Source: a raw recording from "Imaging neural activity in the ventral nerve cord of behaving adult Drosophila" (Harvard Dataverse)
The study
The authors open the dorsal thorax of adult female Drosophila, removing flight muscle and part of the gut, and image the ventral nerve cord by two-photon microscopy while the tethered fly can move its legs on an air-supported ball.

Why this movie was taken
It is one of three pan-neuronal (GMR57C10-Gal4) trials here; the collection was used to develop image registration and to relate nerve cord signals to behaviour. Left: one horizontal section, 0.43 µm/px, orientation unrecorded; cyan is GCaMP6s (calcium), red is tdTomato (activity-independent), white is both. Cyan rising relative to red suggests calcium; changes shared by both suggest tissue motion, which is uncorrected. Right: simultaneous infrared side view, scale unknown; yellow is a computed tint marking pixels that moved. 300 frames, 0.992 s apart, 0-296.5 s; one scan and one video snapshot per frame, so steps and walking direction are not resolved. Air puffs at 10.5, 24.1, 47.9, 63.3, 66.4, 77.5, 85.4, 87.3, 124.5, 153.1, 236.2, 241.4, 274.8 and 278.9 s; behaviour is otherwise spontaneous. No control group.

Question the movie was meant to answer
Does the nerve cord's calcium signal change with the fly's behaviour, where, and how far can such changes be told from tissue motion?

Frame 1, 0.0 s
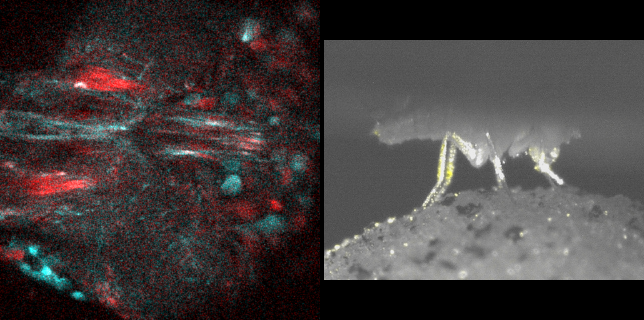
The ventral nerve cord is the fly's counterpart of a spinal cord. Descending axons from the brain bring commands, leg sensory axons report load and joint position, and interneurons in the neuropil combine these to drive the motor neurons that move the legs. Cell bodies sit in an outer rind, while synapses fill the core. Because nearly all neurons carry both markers, GCaMP6s should rise over tdTomato wherever calcium climbs with firing; the experiment asks whether and where this accompanies spontaneous movement or air puffs.

Here axon bundles run lengthwise on both sides of the midline, flanked by finely textured neuropil and by round somata at one end and along one edge. The neuropil is dim in both markers, so no broad activation is evident before the first puff. Two thick, roughly mirror-placed bundles are rich in tdTomato but poor in GCaMP6s, while some edge somata show the reverse. One frame cannot separate resting calcium from unequal expression of the two proteins, so later changes within each structure matter more.

The fly stands with its legs on the ball, and the motion tint along one pair of leg segments suggests a small leg adjustment; tint on the ball's specks may mean slight rolling, or just noise. The cord is probably near baseline.

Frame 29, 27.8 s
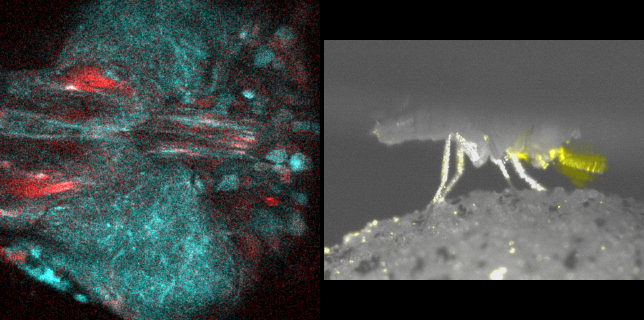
Calcium has risen in the paired neuropil lobes while the fly works its forelegs: GCaMP6s reaches about three times its resting level toward the soma-rich end on both sides of the midline, but only about twice beside the tdTomato-rich bundles, without a comparable gain in tdTomato. The forelegs, assuming the abdomen marks the rear, are lifted forward and blurred by motion. This looks like foreleg rubbing, though one snapshot cannot show the cycle. Leg interneurons, motor neuron dendrites and returning sensory input probably all contribute. The long axon tracts change far less, so the rise is concentrated where synapses lie.

A shorter bout came first. At 15.9 s, more than 5 s after a puff, all the legs and the ball moved, and both lobes reached almost twice rest at 16.9 s, then decayed to near rest by 22.8 s. The movement beside the planted foreleg at 18.8 and 22.8 s is a rounded swelling beneath the head, probably the proboscis, and does not slow that decay. Legs also moved in the scans containing the 10.5 and 24.1 s puffs. The first was followed by only a slight rise; the second led straight into foreleg action, so the duration of movement probably matters more than the puff.

The tissue also shifted: the tdTomato-rich bundles moved 3 to 4 µm along the cord and different somata appeared, so a changed plane may explain part of the rise, and individual somata cannot be compared safely.

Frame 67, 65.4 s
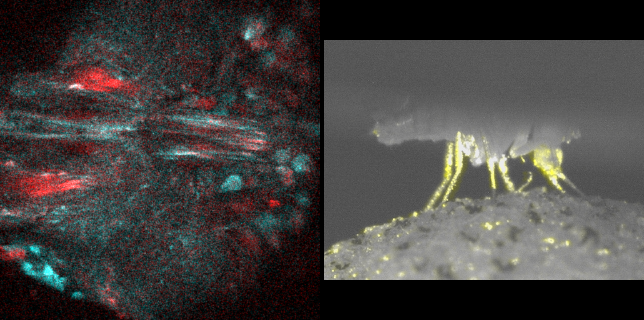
The leg circuits fire in repeated bouts, and calcium drains each time the fly stops. After a partial decline at 33.7 s, with the forelegs lowered, GCaMP6s reaches its highest level so far at 40.7 s, over four times rest toward the soma-rich end but only about twice beside the tdTomato-rich bundles, as the forelegs are again lifted and blurred. By 46.6 s all legs are planted and the lobes are near rest. This rise began around 35.7 s, almost 12 s after the last puff, so it was probably self-generated. Through the fall the bundles barely move, favouring a real calcium drop, although the edge somata visible during foreleg action give way to a different set during standing, so posture shifts the plane too.

Two short bouts follow. The legs move in the scan containing the 47.9 s puff, and both lobes rise to between one and a half and two times rest. At 54.5 and 55.5 s all the legs and the ball move without a nearby puff, and both lobes pass twice rest before fading by about 61 s. In this whole-body bout neuropil beside the bundles rises as much as the soma-rich end, unlike during foreleg action.

The 63.3 s puff draws only slight movement and no calcium rise. At 65.4 s the legs and ball barely move, a swelling that is probably the proboscis shows beneath the head, and the neuropil stays dim.

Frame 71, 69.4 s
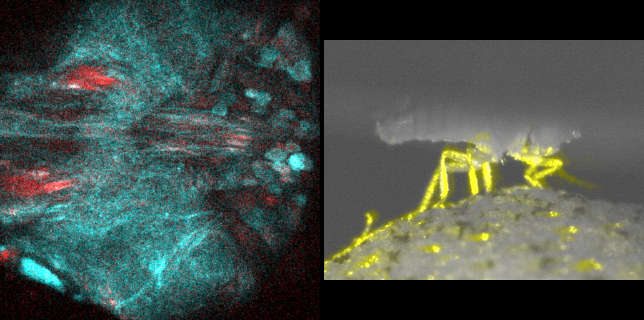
The neuropil is building a calcium response as the fly moves all its legs. GCaMP6s climbs in both lobes over about 3 s from 66.4 s, the time of a puff, to roughly three times rest, with no comparable tdTomato gain. Meanwhile the legs change stance, a hind leg swings out backward at 68.4 s, and motion tint spreads over the ball, suggesting walking or a struggle rather than foreleg rubbing alone. Such a gradual climb suits GCaMP6s, which is slow and sums activity over successive movements.

Oblique, branching processes near the edge of one lobe brighten more steeply than the neuropil around them. They may be motor neuron dendrites or leg sensory axons, but their identity is unproven. That lobe also looks ahead of its partner in the first scan, but the laser reaches it later within each one-second scan, so the lead probably reflects scanning order rather than earlier firing.

Through 68.4 s the tdTomato-rich bundles stay almost in place, so this part of the rise is probably real calcium. By 69.4 s they have slid along the cord and different somata appear, so that last gain is less certain.

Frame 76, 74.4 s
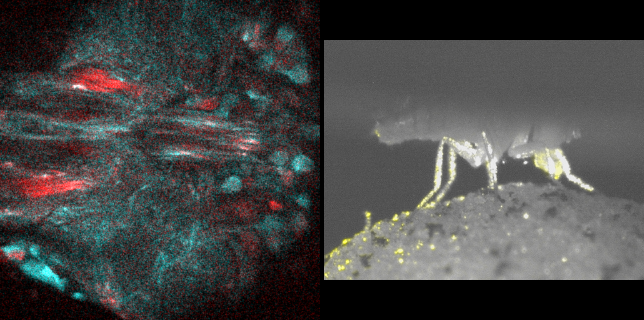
The neuropil's calcium response decays over several seconds after the fly plants its legs, from 70.4 s on. The tissue slides within one scan as the fly settles, swapping some visible somata, yet both lobes are still bright in GCaMP6s at 70.4 s. Brightness therefore outlasts the displacement, which makes the uncertain gain at 69.4 s more likely to include real calcium.

From 70.4 to 74.4 s the tdTomato-rich bundles and somata hardly move, while the lobes dim steadily. One branched process keeps its shape and fades in place, strong evidence that calcium is falling rather than the plane changing. Firing probably dropped when the legs stopped; calcium clearance and slow unbinding from GCaMP6s would then stretch out the decline, though lingering activity may add to it. The longitudinal tracts lose less signal.

A hind leg moves briefly at 73.4 s without interrupting the decline, so its recruitment was probably too small, brief or far from this plane to register.

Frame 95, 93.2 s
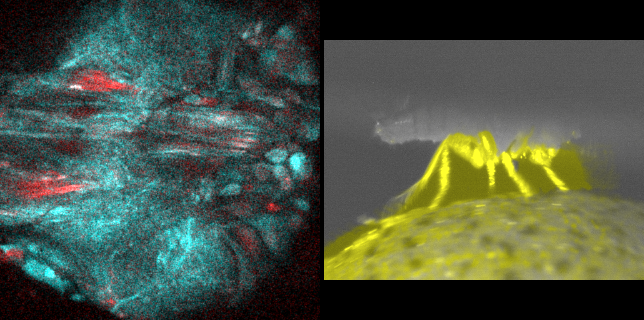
The leg circuits fire in three bouts, and each whole-body movement recruits both lobes within a scan or two. The legs and ball move in the scan containing the 77.5 s puff. At 77.3 s the oblique branched processes and their lobe have brightened while the other lobe has not, but that lobe is scanned later in each second, so scanning order probably explains the difference. By 78.3 s both lobes are at two to three times rest. They fade by 83.3 s as the fly stands, then rise to two to three times rest again from 85.3 s, as the legs move through the puffs at 85.4 and 87.3 s.

The branched processes return each time in the same shape and place beside nearly stationary tdTomato-rich bundles, and brighten more steeply than neuropil around them. This is probably repeated calcium entry into leg-related neurites, whether motor or sensory.

Calcium partly declines during standing at 90.2 s. From 92.2 s the ball blurs and all the legs move, probably in walking or a struggle, and by 93.2 s both lobes and the neuropil near the midline are bright. This bout starts about 5 s after the last puff, so it may be self-generated. Some edge somata differ, so a plane shift may add to it, but the bundles stay close to their places without gaining tdTomato.

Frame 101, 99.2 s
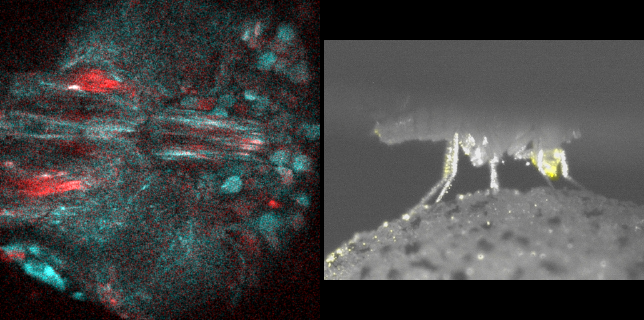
The cord is returning toward baseline after the bout, with neuropil calcium draining over about 4 to 5 s once the fly plants its legs. GCaMP6s stays high at 94.2 s as the fly changes stance, then falls steadily in both lobes from 95.2 s, when the legs are down and the ball is nearly still. This repeats the slow decline after the previous bout, without a nearby puff, so it probably reflects reduced leg-circuit firing followed by calcium clearance and slow sensor kinetics.

The oblique neurite shows most clearly at 94.2 s, running to the neuropil's edge. That course suits a motor or leg sensory fibre near a nerve root, but its length then may owe something to a small tissue shift. From 95.2 s it fades in place beside stable tdTomato-rich bundles, so calcium really is falling there.

Tracts and several edge somata dim much less. Slight movement near the foreleg at 95.2 and 99.2 s does not visibly interrupt the decline.

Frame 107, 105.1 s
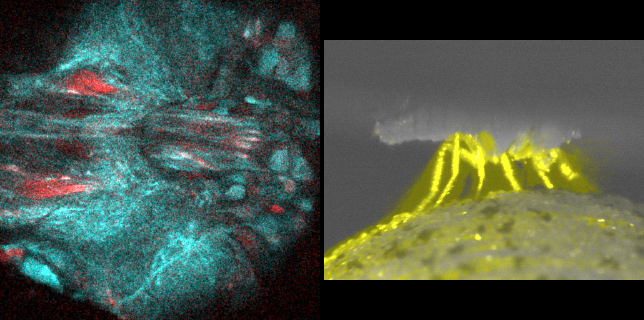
The leg circuits switch on again without a puff: the last was about 15 s before this bout, so the command was probably generated internally. The neuropil finishes its decline by 101.1 s and is still dim at 102.1 s, when the legs hold nearly the same stance but motion tint marks the onset of movement. By 103.1 s the legs have changed posture, the oblique branched neurite stands out and both lobes begin to brighten. GCaMP6s then climbs through 105.1 s, spreading to neuropil near the midline, as the legs keep changing position and the ball blurs, probably in walking. One scan per second cannot show whether motor firing or sensory feedback came first.

The tdTomato-rich bundles stay nearly in place and gain no brightness, favouring real calcium. Midline tracts bend and some somata change from 104.1 s, making later local gains less certain. But the neurite already reached the edge at 103.1 s, so its length at 94.2 s probably owed less to tissue shift than I suggested.

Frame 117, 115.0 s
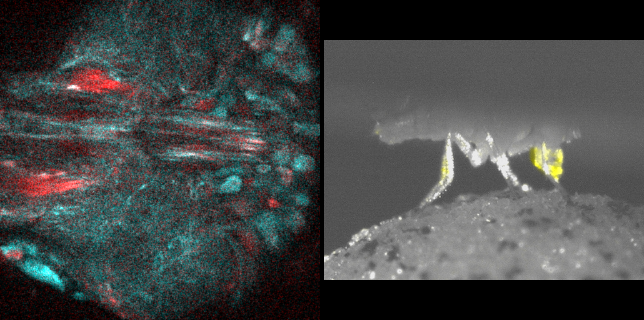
The leg circuits pass from whole-body movement to foreleg action at about 109 s, then calcium drains back toward baseline as the fly stands. Both neuropil lobes remain strongly bright in GCaMP6s at 107.1 and 108.1 s while the legs change stance and the ball moves. From 109.1 to 111.1 s the ball is nearly still and the forelegs reach forward, blurred. The lobes stay near four times rest toward the soma-rich end, while neuropil beside the tdTomato-rich bundles drops from above three and a half times rest to below three. Ongoing foreleg drive probably sustains the soma-ward part, with leftover calcium adding to it.

The bundles slide along the cord between 108.1 and 110.1 s and other somata appear, so the straight bright fibres along the lobe's edge then may come from a different plane. By 112.1 s the bundles are back near their 107.1 s positions, yet the lobes are dimmer, so the net calcium fall is probably real. The branched neurite then fades in place through 115.0 s. At 112.1 and 115.0 s a rounded swelling beneath the head, probably the proboscis, appears beside a still foreleg and does not interrupt the decline.

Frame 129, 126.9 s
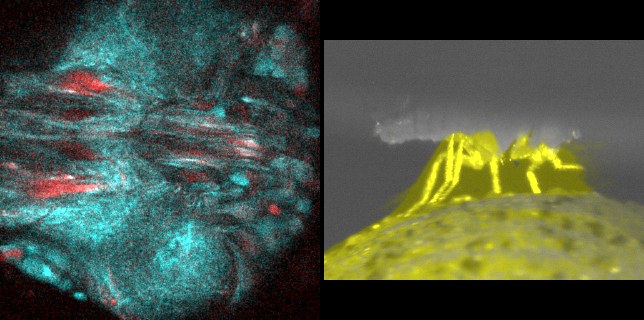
The leg circuits rest, then restart in a clear response linked to a puff. From 115.0 to 123.0 s the fly stands and residual neuropil calcium drains to a low baseline. A rounded swelling beneath the head, probably the proboscis, appears several times around 118 to 122 s and recruits nothing obvious. The bright edge cells dim along with the lobes, though less steeply and partly hidden by display saturation, so their signal does seem to follow leg activity.

The legs start moving in the scan containing the 124.5 s puff, and at 124.9 s all visible legs have changed stance and the ball blurs. Both lobes are at about one and a half to two times rest, with curved, branching neurites standing out in one, beside nearly stationary tdTomato-rich bundles and unchanged somata, so this rise is probably real calcium. By 126.9 s, as vigorous leg movement continues, GCaMP6s is strong in both lobes and toward the midline. Two bright territories with a dimmer band between them may be separate leg-related compartments.

The puff probably triggered movement: every earlier puff also coincided with some leg movement, at least slight. Air pushing the legs or ball could contribute, and timing within a scan is unresolved. At 126.9 s the bundles are displaced in opposite directions within one scan, so tissue motion colours local detail.

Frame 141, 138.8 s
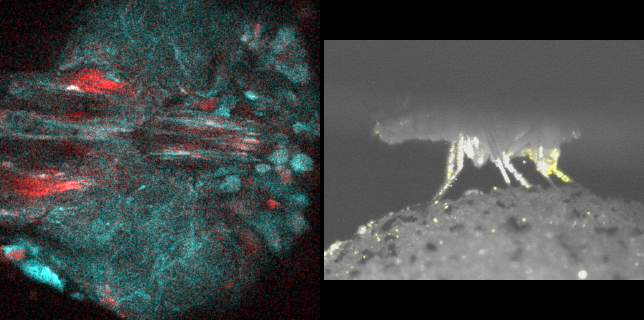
The leg circuits stay active as whole-body movement gives way to foreleg action, then quiet once all the legs are planted. Whole-body movement eases at 128.9 s but is vigorous again at 129.9 s. From 130.9 to 135.9 s the rear legs stand and the forelegs reach forward, blurred. Over this time neuropil beside the tdTomato-rich bundles falls from above three times rest to about two and a half, while the lobes toward the soma-rich end stay near four times rest. The bundles slide by about 5 µm as foreleg action begins but then stay within about 3 µm, so the later divergence probably reflects real calcium and supports separate leg compartments; the persistent one may serve the forelegs, though the cord's orientation is unknown.

The straight fibres at the lobe's edge return during foreleg extension, as at 110.1 s, and are gone by 136.8 s when the forelegs lower. Some somata change too, so posture probably carries them through the plane, though they may also be active. From 136.8 to 138.8 s both lobes dim beside nearly stationary bundles, so calcium is clearing. A swelling beneath the head at 137.8 and 138.8 s, probably the proboscis, recruits nothing obvious.

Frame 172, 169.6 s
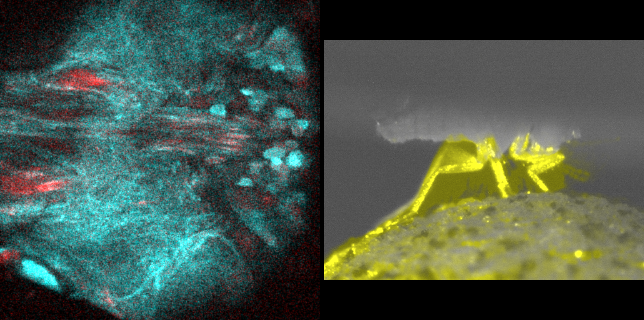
The leg circuits first rest, then enter a long active period beginning around a puff. While the fly stands, calcium drains to a very low level by 148.7 s, completing the earlier decline, although a swelling beneath the head, probably the proboscis, recurs. The legs move in the scan containing the 153.1 s puff, and by 153.7 s both lobes have reached about twice rest, with the curved neurites standing out in one. At 154.7 s the legs are still and GCaMP6s remains near that level. The tdTomato-rich bundles and somata are almost unchanged, so this is probably real calcium linked to the puff.

The legs move again from 155.7 s. At 159.7 s the forelegs reach forward, and the lobes are near four times rest toward the soma-rich end while neuropil beside the bundles and midline stays lower. After whole-body movement from 161.6 to 163.6 s, the midline has brightened too at 164.6 s, when only the forelegs still move clearly. Bundles and many somata again resemble 148.7 s, making this a nearly plane-matched calcium rise, perhaps from circuits coordinating both sides. Activity remains broad at 169.6 s as a hind leg sweeps and the ball moves, probably sustained internally so long after the puff.

The straight edge fibres appear at 159.7 and 169.6 s with shifted bundles and different somata, but not at 164.6 s, strengthening the plane-shift explanation.

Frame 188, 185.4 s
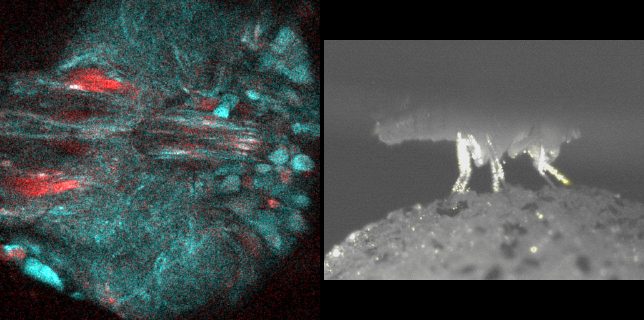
The leg circuits sustain their drive until at least 177.5 s, then wind down as whole-body movement gives way to foreleg action and finally standing. With no puff since 153.1 s, this continuing activity is probably self-generated. By 180.5 s the ball is nearly still and the rear legs are planted, but the forelegs reach forward, blurred, and both lobes and the midline stay bright in GCaMP6s. At 182.5 s the forelegs are still extended, yet neuropil near the midline and the tdTomato-rich bundles dims beside stationary bundles, while the lobe toward the soma-rich end holds more signal. This repeats the earlier divergence and modestly supports a foreleg-related compartment.

When the forelegs are planted at 185.4 s, the bundles slide and somata change, so comparison with 182.5 s is unsafe. Bundles and midline tracts instead resemble 177.5 s, when the oblique edge fibres were bright. Their near-disappearance, without tdTomato loss, probably reflects falling calcium, so plane shift alone does not explain their visibility.

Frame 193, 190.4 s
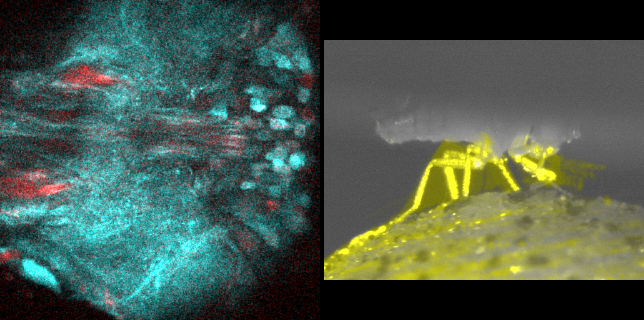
The leg circuits restart after a pause of about 3 s, more than 33 s after the last puff, so this bout was probably generated internally. At 186.4 s the snapshot still shows the standing posture, although the motion tint records leg movement during that scan; calcium has fallen to about twice rest rather than to baseline. The two views are not matched finely enough to show whether movement or calcium came first. By 187.4 s all visible legs have changed position and GCaMP6s rises in both lobes, then builds through 189.4 s as stepping-like postures continue and the ball blurs.

The oblique branched neurite emerges from a faint trace and strengthens in place out to the lobe's edge. Through 188.4 s the tdTomato-rich bundles move only a few micrometres without brightening, so this is probably calcium entry, into leg motor or sensory fibres. Neuropil near the midline joins in, perhaps reflecting coordination between sides.

By 190.4 s the activity is broad, but the bundles have slid, the somata differ and midline fibres fade in both markers, so a plane shift makes the last local gains less certain.

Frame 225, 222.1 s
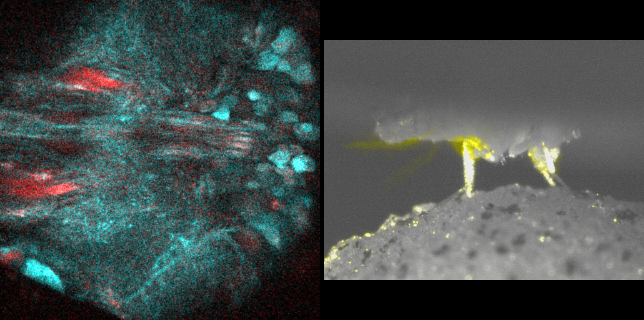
The leg circuits keep running in a long bout with no puff since 153.1 s, and the most active neuropil changes with the legs at work. From 197.3 to 201.3 s the rear legs are planted and the forelegs reach forward, blurred; GCaMP6s stays above four times rest toward the soma-rich end but sinks to about two and a half times rest beside the tdTomato-rich bundles and is weak at the midline, as in earlier foreleg bouts. Whole-body and foreleg movement then alternate until about 215 s. From 216 to 221 s the hind legs extend backward and become the most active; the soma-ward signal falls until it no longer exceeds that beside the bundles, while the midline holds about twice rest.

This shift with the working legs strengthens the case for separate leg compartments, with the soma-rich end probably nearer the foreleg segment. The bundles slide by a few micrometres, so fine detail is less certain.

At 222.1 s the other visible legs stand, but a hind leg is raised and sweeps back along the abdomen, probably grooming it. Both lobes have nevertheless dimmed to about twice rest, and the oblique neurite is only faintly visible. Hind-leg circuits lie in the third thoracic leg neuropil [PMC13384506], so they are probably largely outside this field, though falling calcium from the previous bout could mask a small response.

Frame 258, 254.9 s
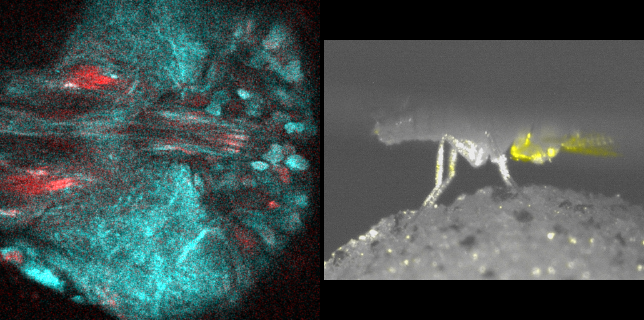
The fly finishes a hind-leg action, rests and then restarts its leg circuits, and the active neuropil shifts along the cord as behaviour changes from whole-body movement to foreleg action. The hind leg keeps sweeping along the abdomen until about 226 s while calcium continues to fall, so this action recruits little here. Calcium is near rest by 233.0 s while the fly stands. All the legs move in the scan containing the 236.2 s puff, but for only about a second, and GCaMP6s peaks at one and a half times rest by 237.0 s. The puff therefore evoked movement, and so short a movement probably explains the small response.

The legs move again from the scan containing the 241.4 s puff. At 243.9 s all visible legs and the ball blur, and GCaMP6s is strongest beside the tdTomato-rich bundles. By 249.9 s the rear legs are planted and the forelegs extended; activity covers both lobes, with oblique fibres converging on one edge. At 254.9 s, during further foreleg motion after a brief pause, the soma-ward lobes are above four times rest while neuropil near the bundles and midline has dimmed.

The bundles slide by about 3 µm between 243.9 and 249.9 s, so that change may partly reflect the plane, but they lie within about 1 µm at 249.9 and 254.9 s, making this good evidence for a foreleg compartment toward the soma-rich end. Some somata change, so fine fibre detail remains uncertain.

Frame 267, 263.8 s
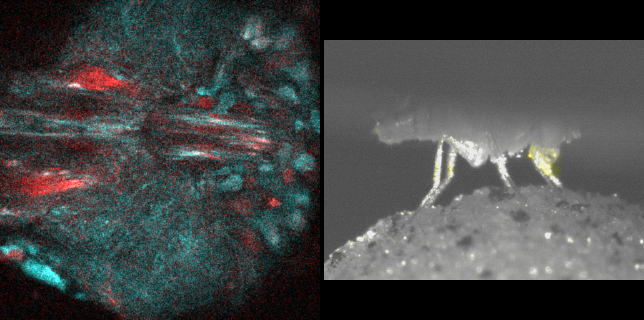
The fly ends its foreleg action and the foreleg-related circuits fall quiet. Through 258.8 s, more than 17 s after the last puff, the extended forelegs keep moving, probably rubbing, while the other visible legs stand. GCaMP6s stays near four times rest in both soma-ward lobes but low near the midline and tdTomato-rich bundles. This divergence now lasts for several scans with similar bundles and many of the same somata, further supporting a foreleg compartment.

As the forelegs lower at 259.8 s, the straight edge fibres break up and finer, curved neurites appear; by 260.8 s a soma with a long process toward the midline has entered view. Posture is therefore probably changing the plane, and this early dimming is ambiguous. From 260.8 to 263.8 s, however, that soma, its process and the bundles stay recognisable while the lobes and fine neurites fade, without matching tdTomato loss, so calcium is probably clearing. A slight swelling beneath the head at 263.8 s, probably the proboscis, evokes no visible response.

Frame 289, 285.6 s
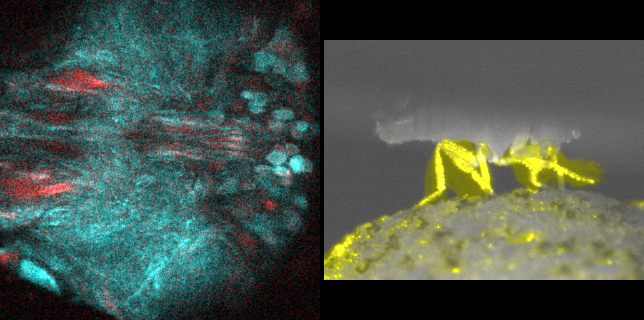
The leg circuits rest, restart modestly at two puffs, then become broadly active. Neuropil calcium reaches a low baseline by 270.7 s as the fly stands. The legs are still at 273.7 s and move, with the ball, in the scan containing the 274.8 s puff; GCaMP6s rises to about one and a half times rest by 275.7 s and declines as the fly stands. The legs move again in the scan containing the 278.9 s puff and the next one, and both lobes reach about twice rest at 279.6 s. Puff and movement cannot be ordered within a scan, but stillness just before each favours the puffs as triggers. Both movements are short, and the responses are correspondingly small.

At 281.6 s the legs are planted, yet the neuropil stays above baseline. Bundles and the soma with its midline-directed process remain in place, so this leftover rise is probably real calcium.

A third bout starts at 282.6 s, almost 4 s after the last puff, so it may be self-generated. By 285.6 s both lobes, the midline and the oblique fibres are bright, with a foreleg extended, other legs blurred and the ball moving. This broad pattern fits whole-body drive, but shifted bundles and new somata show a plane change that may exaggerate fibre detail.

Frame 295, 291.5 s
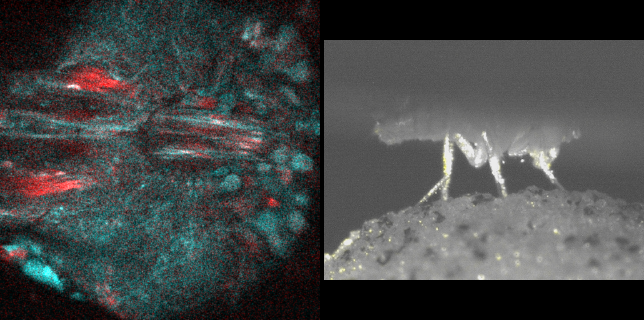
The leg circuits pass from whole-body drive to a brief foreleg action and then shut down, and neuropil calcium drains once the legs are planted. At 286.6 and 287.6 s the ball is nearly still and the rear legs stand, while the forelegs reach forward and blur. GCaMP6s stays high in both lobes and becomes somewhat stronger toward the soma-rich end, but the midline dims little. This is only weak support for the foreleg compartment, perhaps because about 2 s is too short for earlier whole-body calcium to clear.

As the forelegs lower at 288.6 s, the tdTomato-rich bundles slide, some somata change and the straight edge fibres give way to finer, curved neurites, so dimming at that step is ambiguous. From 288.6 to 291.5 s, however, bundles and most somata hold their places while those neurites and both lobes fade. Calcium is therefore probably falling, with slow sensor kinetics stretching the decline. The midline tracts lose much less, and a swelling beneath the head at 289.6 s, probably the proboscis, does not interrupt it.

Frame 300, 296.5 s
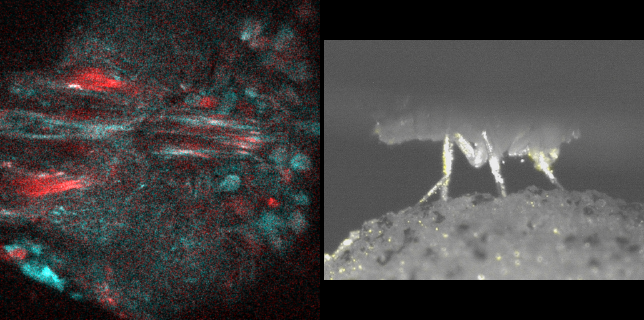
The leg circuits finish the trial at rest, as neuropil calcium drains to a low level while the fly holds its stance. GCaMP6s falls in both lobes, mostly by about 294.5 s and more slowly after, while the tdTomato-rich bundles, midline tracts and most somata stay in place, so this is a plane-matched calcium decline. The midline tracts and bright edge cells lose much less, and a few fine neurites beside one bundle remain faintly visible.

The structure beside the planted foreleg swells outward and returns at 292.5 and 295.5 s, without interrupting the decline. Its rounded outline beneath the head and the still leg tip suggest proboscis extension, repeated whenever the fly stands. Proboscis motor neurons have their dendrites in the brain's subesophageal zone [PMC7316511], which would explain the quiet leg neuropil, though the side view cannot settle it.

Across the trial, calcium follows sustained leg use. Puffs reliably accompany leg movement, but the size of the response follows how long the legs then keep moving. Posture-linked plane shifts limit claims about single cells.

